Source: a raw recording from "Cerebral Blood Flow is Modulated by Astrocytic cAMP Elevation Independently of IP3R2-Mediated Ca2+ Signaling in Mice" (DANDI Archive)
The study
The authors ask whether a rise in cAMP in mouse cortical astrocytes changes blood vessel diameter, and whether this needs calcium release through the IP3 receptor type 2. A blue-light-driven, cAMP-making enzyme (bPAC) is expressed in astrocytes by AAV; controls, receptor knockouts, startle and whisker stimulation are compared.

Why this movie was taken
It is one of many recordings, not chosen for what it shows, and may be uneventful. This is a control mouse (comparison group for bPAC mice; C57BL/6J, female, 10 weeks, awake). Somatosensory cortex is seen from above with a one-photon macroscope. A red astrocyte calcium indicator brightens as calcium rises; vessels are dark and single cells are not resolved. Left: fluorescence. Right: smoothed change from the first 14 s (grey none, white brighter, black dimmer; ±23.1%). Blue light is on from 14.2 to 15.2 s; the even flash then is light leaking into the camera. The clip is an excerpt, 0 to 89.4 s, 150 frames about 0.6 s apart, each averaging three raw frames. Motion and bleaching are uncorrected; blood volume and movement also alter brightness. Scale not recorded; the view may be rotated or mirrored.

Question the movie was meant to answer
Does brightness over the cortex or its vessels change in a control mouse around a blue-light pulse, and if so when and where?

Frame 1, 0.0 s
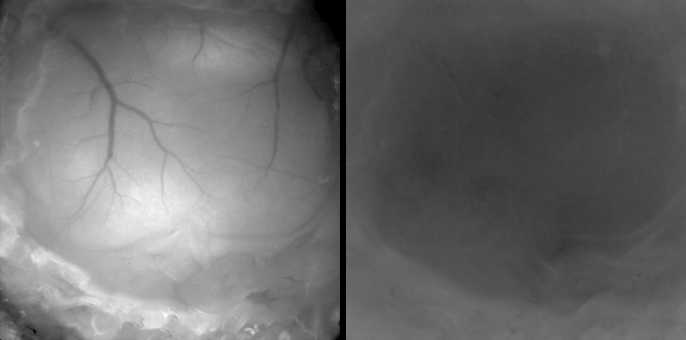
Astrocytes tile this awake mouse's somatosensory cortex and wrap its vessels with endfeet. Noradrenaline released during arousal is known to raise their calcium, largely through IP3 receptor type 2, the store-release channel under study. Their calcium indicator makes the cortex glow, pooled over many unresolved cells, while haemoglobin absorbs light and leaves the surface vessels as dark, tapering trees; arteries and veins cannot be told apart from this view alone. In bPAC mice, blue light would make cAMP inside astrocytes. This control mouse tests what the light, or the animal's own arousal, does without that enzyme, so any response here cannot be credited to bPAC-made cAMP.

No pulse has been given yet. The vessels are filled and sharply outlined, and the cortex already sits well below its average for the first 14 s, by roughly a tenth, so brightness must be higher at some point before the light arrives. Astrocyte calcium may therefore be low now and rise spontaneously, perhaps with arousal. However, the tissue around the window is dimmer too, though less so, which suggests that excitation light or scattered glow contributes. Blood volume could also play a part. Faint vessel outlines in the change map fit slight movement or a small calibre difference.

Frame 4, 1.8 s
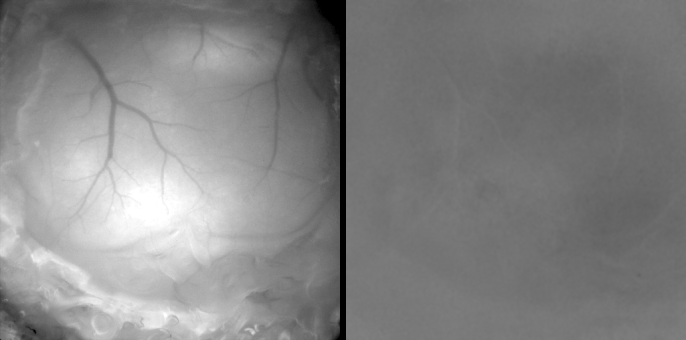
The astrocyte network is probably raising its calcium spontaneously, well before any blue light. Over 1.8 s the cortex climbs from roughly a tenth below its first-14-s average to only a few percent below, fastest in the last step. Tissue outside the window on the bright-bone side brightens less, so a lamp drift affecting everything equally cannot explain it all, although scattered cortical glow, a start-up change in excitation or a fall in blood volume could contribute. The rise is broad but uneven, with patches on the side nearer the second large vessel tree lagging, which fits many astrocytes responding together, perhaps to noradrenaline during arousal.

The main vessel tree turns paler than the cortex in the change map at 0.6 to 1.2 s, then largely fades. Its dark profile in the fluorescence is no narrower while it is pale, so this pallor is not constriction; less contrast between blood and the glow over it is likelier. By 1.8 s the trunk's profile is perhaps 3% narrower, too little to interpret yet.

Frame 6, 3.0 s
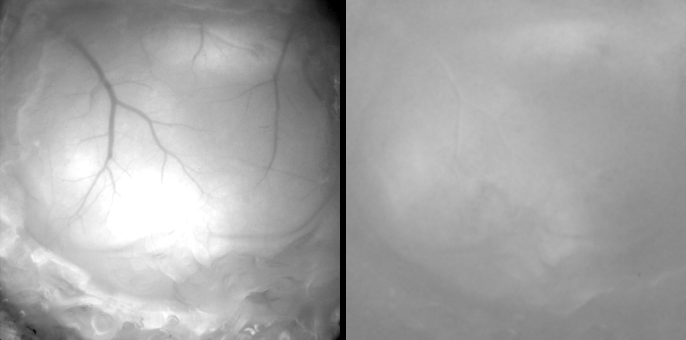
The astrocyte network keeps raising its calcium, and the rise now has a clear regional pattern. The cortex passes its first-14-s average by 2.4 s. At 3.0 s it stands roughly 5 to 10% above it, highest beside the outer branches of the main vessel tree and around the small vessel tree at the window's edge. Cortex near the second large tree lags, and the bone-side tissue outside the window gains only a few percent. This patchiness makes lamp start-up a weaker explanation. Many astrocytes are probably releasing stored calcium together, as noradrenaline during arousal is known to make them do; no blue light has been given, so this is spontaneous. A fall in blood volume could still add some brightness.

The main vessel tree also changes. Its trunk's dark profile becomes about 9% narrower between 1.2 and 2.4 s and the lower branch about 6%, while the second large tree does not narrow. Mild constriction, perhaps by noradrenaline acting on vessel muscle, would look like this. Parts of the main vessel show a pale edge beside a dark one at 3.0 s, so slight brain movement or a focus change along that tree may contribute.

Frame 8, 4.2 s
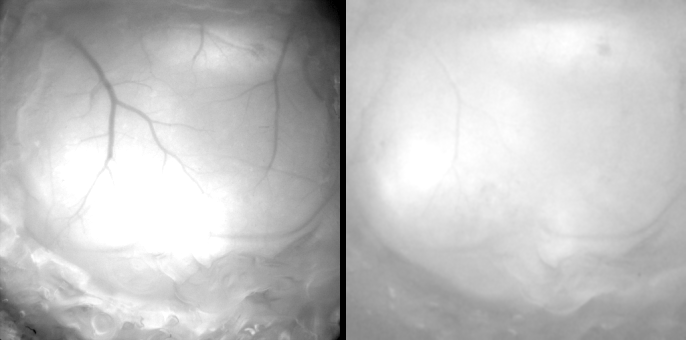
The astrocyte network's spontaneous calcium rise now spreads across nearly the whole window and is still climbing, though more slowly. Most of the cortex goes from roughly 5 to 10% above its first-14-s average to nearly 20%, gaining about 6% in the first 0.6 s and 4 to 5% in the second. Cortex beside the outer branches of the main vessel tree leads and reaches the map's upper limit. Cortex around the second large tree, which had lagged, has largely caught up, so astrocytes there probably joined the same event later. Bone-side tissue outside the window gains much less. This fits a brain-wide signal such as noradrenaline releasing stored calcium in many astrocytes, although arousal itself is not visible.

By 4.2 s the main tree and the large vessel along the window's edge have become slightly darker than the cortex in the change map, where the main tree had been partly paler. This is not dilation: the main trunk's dark profile is still about 9% narrower than at the start. Vessels gaining less light than the astrocytes around them fits better.

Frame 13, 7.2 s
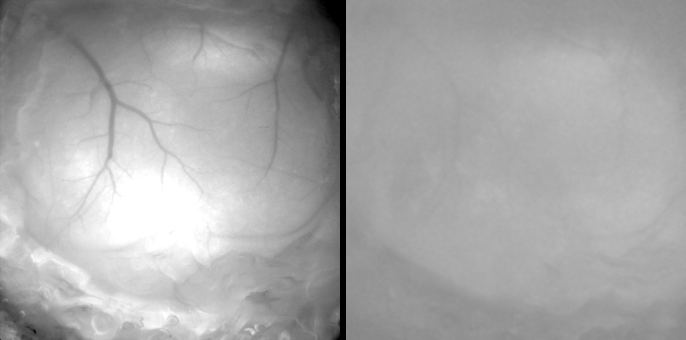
The astrocyte network's spontaneous calcium event peaks and then collapses quickly. Most of the cortex reaches or nears the change map's upper limit at about 5.4 s; where the fluorescence itself is not saturated, the peak is about 22 to 24% above the first-14-s average. By 7.2 s it is only roughly 5 to 10% above. Cortex beside the outer branches of the main vessel tree led the rise and also falls early, ending slightly dimmer than cortex around the small edge tree. This sequence suggests regional differences in timing within one shared event. Calcium is probably being pumped back into stores and out of the cells as the drive fades. Losing most of the signal in under 2 s is brisk for astrocytes, so rising blood volume absorbing light may add to the fall.

The main tree and its branches stand out darker than cortex at 6.0 to 6.6 s, then largely fade as the cortical glow drops; the second large tree darkens too, by a similar share of its own contrast. The main trunk is meanwhile re-widening, still about 6% narrower than at the start at 7.2 s, so the darkness is better explained by vessels gaining less light than by dilation.

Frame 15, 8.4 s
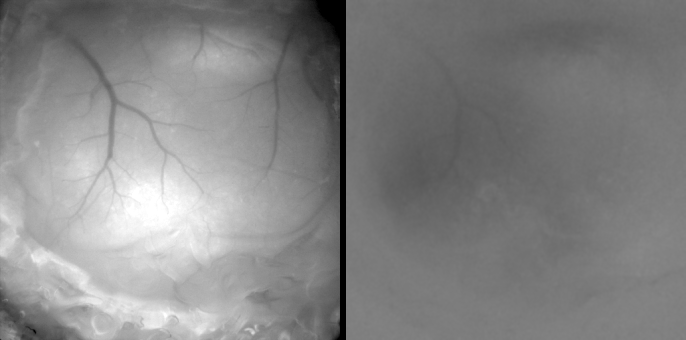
The astrocyte network is probably finishing its spontaneous calcium event, returning toward where it began. Most cortex falls from roughly 5 to 10% above its first-14-s average to about 4% below within 1.2 s. That average includes the event itself, and the cortex started about a tenth below it, so this need not mean calcium has dropped under rest. Cortex on the outer side of the main trunk falls furthest, to about 7% below, while cortex near the second large tree lags at about 2% below. The region that led the rise therefore still leads the fall.

The main trunk and its large side branch remain slightly darker than neighbouring cortex as the glow sinks. Damped glow alone should now leave them paler, so they may hold more blood than during the rise, and extra haemoglobin could help explain so fast a fall. The trunk's dark profile is still recovering from its narrowing and is about 5% below its starting width, so this looks like relaxation back toward rest, not dilation beyond it. A focus shift remains possible, and no blue light has been given.

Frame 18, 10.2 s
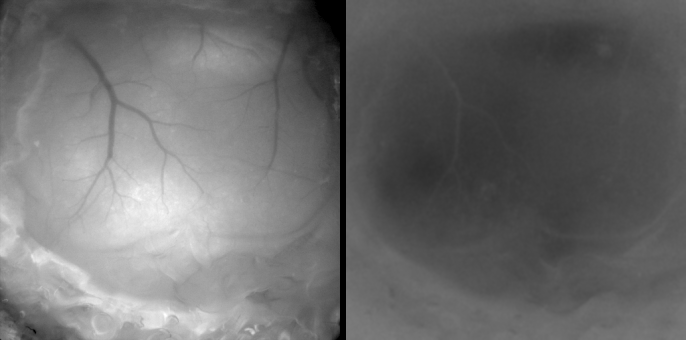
The astrocyte network's spontaneous calcium event has probably run its course. Most of the cortex falls from about 4% to roughly 11% below its first-14-s average, close to where it began. The decline is slower than during the collapse and is still under way, as expected when pumps clear the last of the extra calcium. Cortex flanking the outer branches of the main vessel tree remains lowest, at around 14% below, so blood volume, bleaching or a true dip in calcium could add to the fall. Tissue outside the window dims less.

The main tree loses its darker look by 9.0 s and turns slightly paler than cortex by 9.6 to 10.2 s, as does the vessel along the window's edge. This is not renewed narrowing, because the main trunk's dark profile keeps widening slightly and is now within about 3 to 4% of its starting width. Smaller loss of light over blood than over dimming astrocytes explains the pallor better. No blue light has been given.

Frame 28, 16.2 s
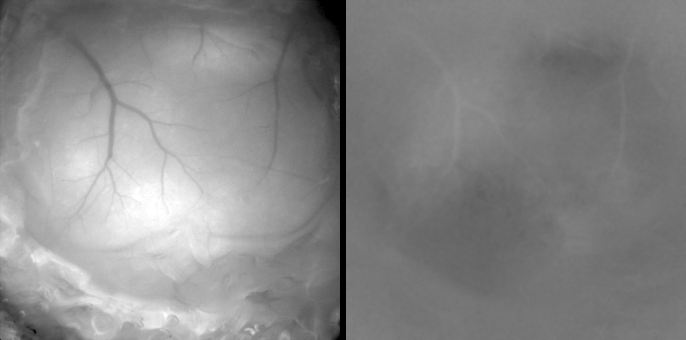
The astrocyte network probably begins a second calcium rise around the blue-light pulse, although this mouse lacks bPAC. Until 13.2 s the cortex still sinks slowly, from about 11% to roughly 15% below its first-14-s average, so the late decline was not quite over. During the pulse, leaked light lifts dim vessels and window margins most, so their pallor then is not narrowing.

By 16.2 s the light is off, yet most cortex stays within a few percent of average, a gain too large to be leak. Cortex flanking the main trunk is highest, slightly above average; cortex between the main tree's lower branches and beside the small edge tree lags at about 4% below, while the outer side that led the first event is close to average. Arousal from seeing the light could release noradrenaline, another spontaneous event could coincide, or blue light could briefly photoactivate the indicator, as with some red sensors (PMC3586699).

The main and second large trees remain faintly paler than cortex. After the light is off, the main trunk's dark profile is about 2% narrower than just before it and the lower branch about 3%, with no change in the second tree. A slight constriction is possible, but so is a small movement or focus change.

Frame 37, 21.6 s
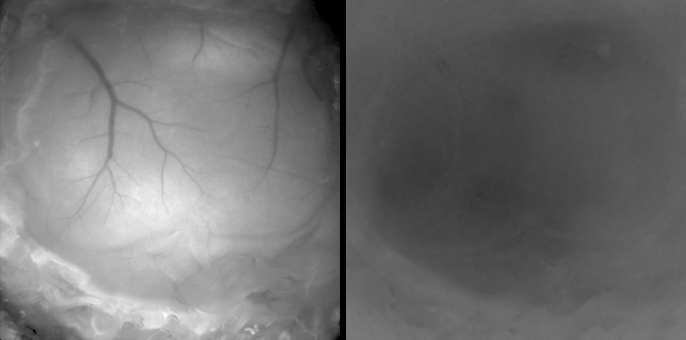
The astrocyte network completes a second, smaller calcium rise and is probably clearing it. Most cortex climbs until about 18.0 s, reaching roughly 5% above the first-14-s average beside the main trunk, then falls to about 10% below by 21.6 s. Continued climbing nearly 3 s after the light ended weakens indicator photoactivation, which decays with a half-life under 1 s in R-GECO1 (PMC3586699), and another recording of this mouse shows no rise after the same pulse. Light-evoked arousal or a coincident spontaneous event fits better, and bPAC is absent. Cortex between the main tree's lower branches stays lower, about 1% above average at the peak, while the outer side that led the first event rises about as high as most cortex.

The main vessel tree is pale at 16.2 s, indistinct at 16.8 s, darker than cortex from 18.0 s and clearest at 19.2 to 19.8 s, then fading. Its darkening while cortical glow drops suggests added blood following the rise, which could also speed the fall. The second and small edge trees darken by a similar share of their own contrast, so this does not single out an artery. The main trunk returns to its pre-pulse width without widening clearly beyond it.

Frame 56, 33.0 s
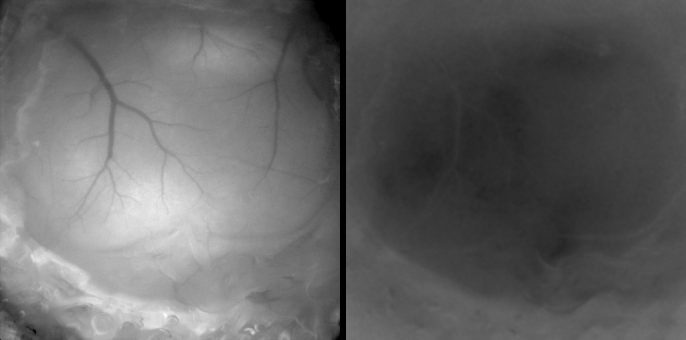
The astrocyte network finishes clearing its second calcium rise and settles near rest. Most cortex falls from about 10% to roughly 16% below its first-14-s average by 27.6 s, quickly at first and then slowly, as expected when pumps remove the last extra calcium. This is close to the floor reached before the pulse, so bleaching and any lasting effect of the light are probably small. A recovery of a few percent, highest at 30.0 s and mostly spent by 33.0 s, is too small to call a new event. Cortex on the outer side of the main trunk and between its branches stays lowest.

The main vessel tree turns pale from about 22.8 s, most clearly at 28.8 to 29.4 s, when the second large tree is faintly pale too, and has nearly vanished by 31.2 s. Cortical brightness is the same at 29.4 and 31.2 s, so damped glow alone is an unlikely cause. Calibre does not follow the pallor either: the main trunk's dark profile is only about 2% narrower at 29.4 s and stays so after the pallor has gone. Changing blood content or a focus shift remains possible.

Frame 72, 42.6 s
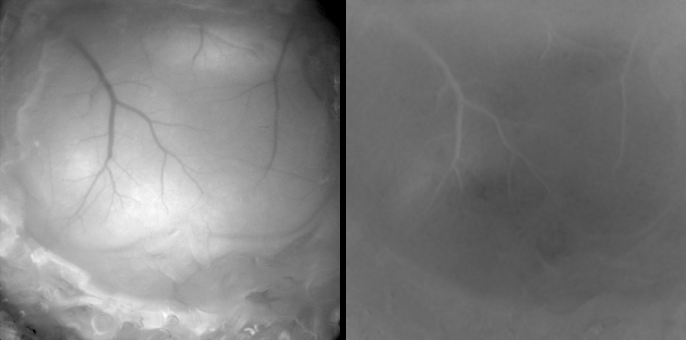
The astrocyte network probably begins a third calcium rise, about 26 s after the blue light ended, so it is most likely spontaneous. Until then, most cortex drifts slightly, recovering to about 12% below its first-14-s average at 36.0 s and sinking to roughly 16% at 40.2 s. It starts upward at 40.8 s and reaches about 6% below by 42.6 s. Cortex on the outer side of the main trunk, among the lowest at rest, now gains most, while cortex between the lower branches lags. Bone-side tissue outside the window also brightens, though less, so movement or falling blood volume may contribute.

The main vessel tree turns pale at 40.8 s and is palest at 42.0 s, joined by the second large and small edge trees. The main trunk's dark profile becomes about 5% narrower by 42.0 s and the lower branch about 3%, with no narrowing of the second tree. Brief constriction, perhaps from noradrenaline acting directly on vessel muscle, would fit. It starts within a frame or two of the cortical rise, so the order says nothing about whether astrocyte calcium drives it. The brain also shifts slightly sideways at 42.0 s, so movement or focus may contribute.

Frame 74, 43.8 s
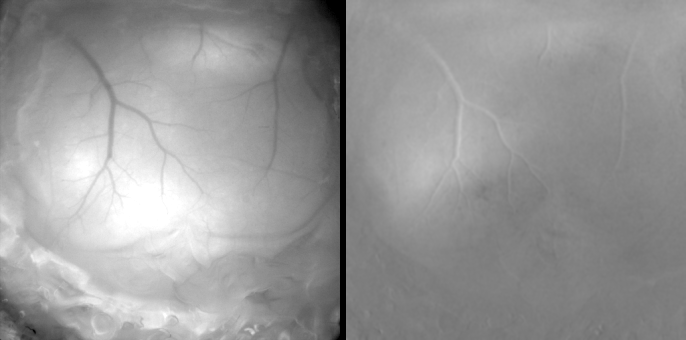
The astrocyte network keeps raising its calcium in this third, probably spontaneous event, and the rise has a clear focus. Most cortex climbs steadily from about 6% below its first-14-s average to about 4% above by 43.8 s. Cortex on the outer side of the main trunk still leads, at nearly 10% above, while cortex between the lower branches still lags. Tissue outside the window gains as well, so scattered glow or falling blood volume may add to the rise. The persistent regional pattern fits astrocytes responding to a shared drive, probably noradrenaline, with unequal strength or timing.

The main vessel tree looks less pale at 43.2 s, then becomes sharp again at 43.8 s with a thin dark edge beside the pale one; the small edge tree shows a similar pairing. This fits slight sideways brain movement, perhaps because the mouse stirred, which explains the flickering edges. The main trunk's dark profile, however, stays about 4 to 5% narrower than at rest throughout, so a mild constriction remains possible beneath the movement.

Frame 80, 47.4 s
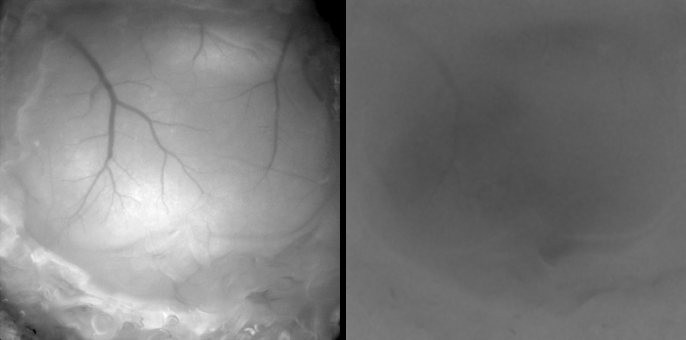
The astrocyte network peaks in its third, probably spontaneous calcium event and quickly loses the signal. Most cortex reaches roughly 10% above its first-14-s average at 45.0 s, and about 15% on the outer side of the main trunk. It then drops to about 8% below by 47.4 s, fastest after 45.6 s. As in the first event, the region that led the rise is now among the dimmest. Calcium clearance probably drives the fall, but tissue outside the window dims too, and added blood may hasten the loss.

All three vessel trees lose most of their pallor together by 44.4 s, as the brain shifts back, so movement probably sharpened it. The main trunk's narrowing outlasts that shift and relaxes gradually, from about 5% at 43.8 s to almost none by 47.4 s, a pace vessel muscle could manage. The main tree meanwhile darkens, is clearest at 45.6 to 46.2 s as cortical glow falls, and fades by 47.4 s. The second large tree darkens by a similar share of its own contrast. This third repeat, without light, fits added blood in surface vessels generally; the main trunk does not widen beyond its resting width.

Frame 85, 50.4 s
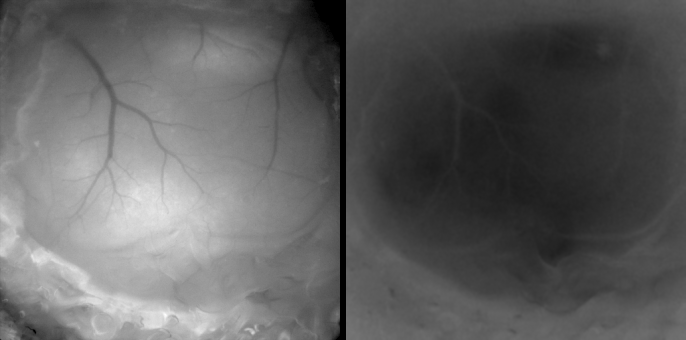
The astrocyte network loses the rest of its third calcium signal, and brightness is still falling when the interval ends. Most cortex drops from about 8% to roughly 16% below its first-14-s average, with a brief pause at 48.0 to 48.6 s. The steep part of the fall ends by that pause and a slower decline follows, so no resting floor has been reached yet. Calcium clearance probably dominates, but added blood or a movement-related change may hasten the fall, since tissue outside the window dims too, though less. Cortex on the outer side of the main trunk is again among the dimmest, now joined by cortex around the small edge tree.

The main vessel tree loses its darkness by 48.0 s and turns pale at 48.6 s, with the second large tree fainter. Its pallor appears quickly, then changes little while cortex keeps sinking, so lower glow alone explains it poorly. The main trunk's dark profile stays at its resting width throughout, so this pallor is not constriction; changing blood content or a focus shift would look similar.

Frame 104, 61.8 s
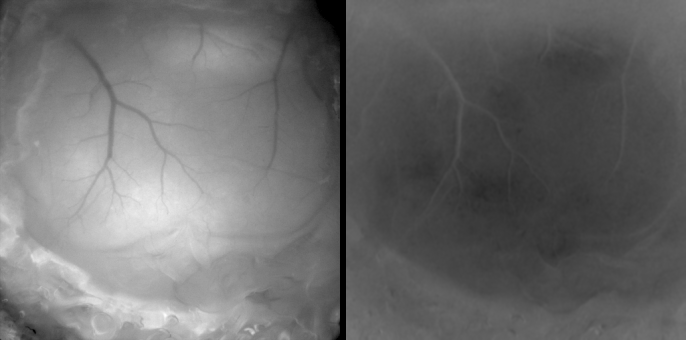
The astrocyte network is probably beginning a fourth calcium rise, some 46 s after the blue light ended and so most likely spontaneous. First the cortex dips to nearly 20% below its first-14-s average at 55.8 s, recovers to about 17% by 58.2 s and slips to about 18% at 59.4 s. Bleaching alone cannot explain a dip that reverses; added blood, or calcium briefly below rest, could. Most cortex then climbs steadily, by 1 to 2% per 0.6 s, to about 11% below by 61.8 s, while cortex between the main tree's lower branches lags, as it did in the third event. Tissue outside the window brightens less.

The main tree stays faintly pale, weakest near 59.4 s, then turns sharply outlined with the second large and small edge trees at 61.8 s. In that one 0.6 s step the main trunk's dark profile becomes about 7% narrower and the lower branch about 4%, while the second large tree changes by only about 2%. Brief constriction during arousal fits, but the brain also shifts sideways at that moment, as the small edge tree's paired dark and pale lines show, so movement or a focus change may account for part of it.

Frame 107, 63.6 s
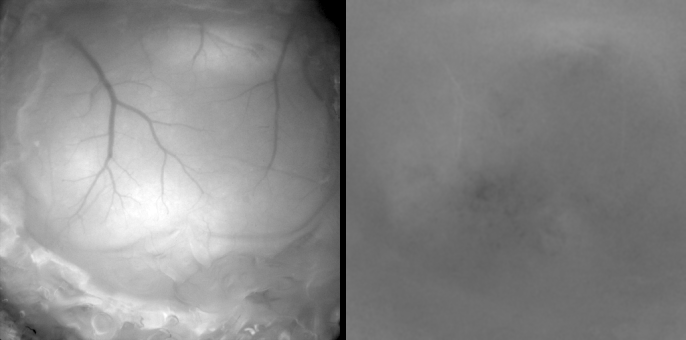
The astrocyte network carries its fourth, probably spontaneous calcium rise onward, and regional differences sharpen. Most cortex climbs steadily from about 11% to about 2% below its first-14-s average by 63.6 s. Cortex on the outer side of the main trunk, among the dimmest at 61.8 s, overtakes most of the window, joined by cortex around the small edge tree, while cortex between the lower branches remains lowest. The lead and the lag beside the main tree repeat the third event, so these astrocyte populations probably differ consistently in how strongly or quickly they answer a shared drive such as noradrenaline. Tissue outside the window gains only a few percent on the bone side, so scattered glow or lower blood volume may contribute.

The main vessel tree's pallor blurs at 62.4 s, sharpens at 63.0 s and is nearly gone by 63.6 s, leaving thin lines; the second large tree fades in parallel. Vessel muscle is unlikely to reverse so quickly, and the flicker follows small sideways shifts of the brain, so movement explains the pallor. The main trunk's dark profile does not flicker with it: it stays about 6% narrower than at rest, which leaves a mild constriction possible.

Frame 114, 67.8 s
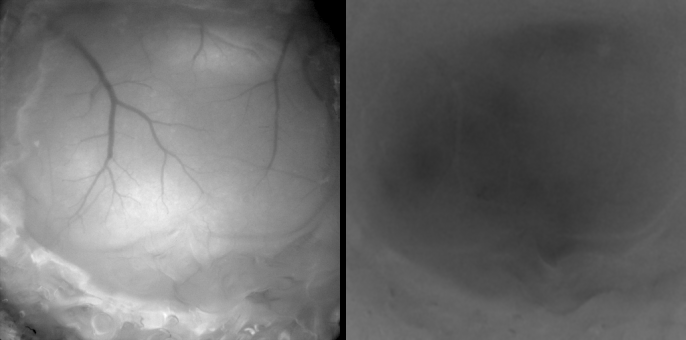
The astrocyte network peaks in its fourth, probably spontaneous calcium event and then rapidly loses the signal. At 64.8 to 65.4 s most cortex is about 4% above its first-14-s average, a weaker peak than in the third event. Cortex around the small edge tree is highest at about 7%, ahead of the outer side of the main trunk at 5 to 6%. The fall is slow until 66.0 s, then steep, reaching about 12% below by 67.8 s. Cortex on the outer side of the trunk again goes from among the brightest to among the dimmest, while cortex between the lower branches swings less. Calcium clearance probably dominates, but tissue outside the window dims too, so added blood or movement may contribute.

The main tree's faint pallor returns at 64.2 s, so it flickered rather than faded. The tree is darker than cortex by 66.0 s, clearest at 66.6 s, and largely faded by 67.8 s. The second large tree's contrast rises by about the same proportion, so added blood in surface vessels fits without pointing to an artery. The main trunk's dark profile meanwhile recovers from about 6% narrower to its resting width over some 3 s, without widening beyond it.

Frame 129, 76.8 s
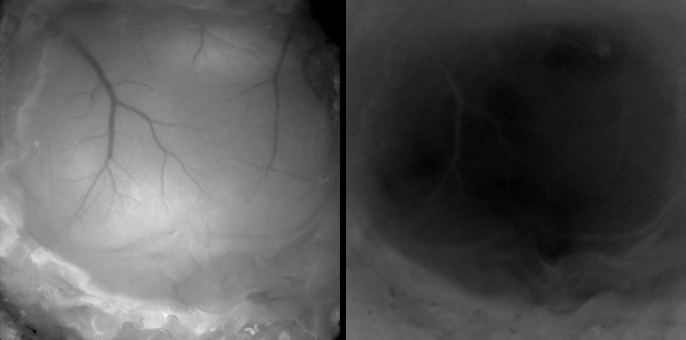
The astrocyte network clears its fourth calcium signal and then sits at its lowest level yet, without starting a fifth event. Most cortex falls from about 12% to roughly 18% below its first-14-s average by 70.8 s. It regains a few percent by 73.8 s, then sinks to about 20% below by 76.8 s, lowest beside the main trunk, between the main tree's lower branches and around the small edge tree. The brief recovery is probably an aborted calcium rise or a passing fall in blood volume. Successive floors have now deepened from about 15% to 20%. Bleaching may explain part, but the same cortex lost only about 3% over 90 s under anaesthesia in another recording, so added blood or calcium below rest could contribute.

The main vessel tree turns pale by 69.0 s, weakens at 70.8 s, is palest at 72.6 s as cortex starts to brighten, and has nearly faded by 75.0 s, with the second large tree fainter in parallel. Its pallor deepens while the cortex brightens, so damped glow is not enough. The main trunk's dark profile dips by only about 2% at 72.6 s and is otherwise at its resting width, so sustained narrowing after the event is not supported; changing blood content or focus fits better.

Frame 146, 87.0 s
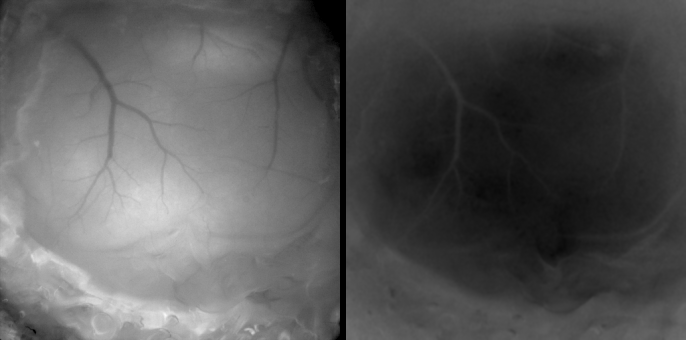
The astrocyte network stays close to its resting floor for most of this interval and may be starting to stir only at the end. Most cortex hovers around 20% below its first-14-s average until 86.4 s, with ups and downs of about 1%, so the floor has stopped deepening noticeably. By 87.0 s it is roughly 2% brighter, including the outer side of the main trunk, usually among the dimmest cortex at rest. That is too small to call a fifth calcium event.

The main vessel tree's faint pallor wavers, then becomes strong and extends into fine branches by 87.0 s, when the second large and small edge trees turn pale too. Similar pallor accompanied the start of the third and fourth events, so renewed arousal is possible. The main trunk's dark profile is still at its resting width, so the pallor is not yet constriction; less blood, or a shared change of focus, would affect all three trees together. Coming over 70 s after the pulse, this is unlikely to be a direct response to the light.

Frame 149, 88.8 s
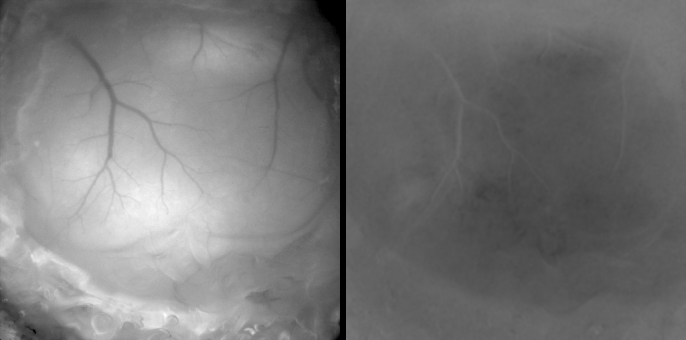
The astrocyte network is probably launching a fifth calcium rise, about 72 s after the blue light ended and so most likely spontaneous. Most cortex climbs steadily from about 18% to roughly 8% below its first-14-s average, so the small brightening I declined to call an event at 87.0 s now looks like its onset. Cortex on the outer side of the main trunk swings from among the dimmest to among the brightest, while cortex between the lower branches lags, as in the third and fourth events. Bone-side tissue outside the window gains less, so scattered glow or lower blood volume may contribute.

All three vessel trees stay paler than cortex, sharpest at 88.2 s and weaker by 88.8 s. The main trunk's dark profile becomes about 7% narrower between 87.0 and 88.2 s and stays so as the pallor weakens. A mild, noradrenaline-driven constriction is therefore possible, although the brain also shifts sideways at 88.2 s and movement or focus may contribute.

Similar rises came before and long after the pulse, so the one around it cannot be securely credited to light.

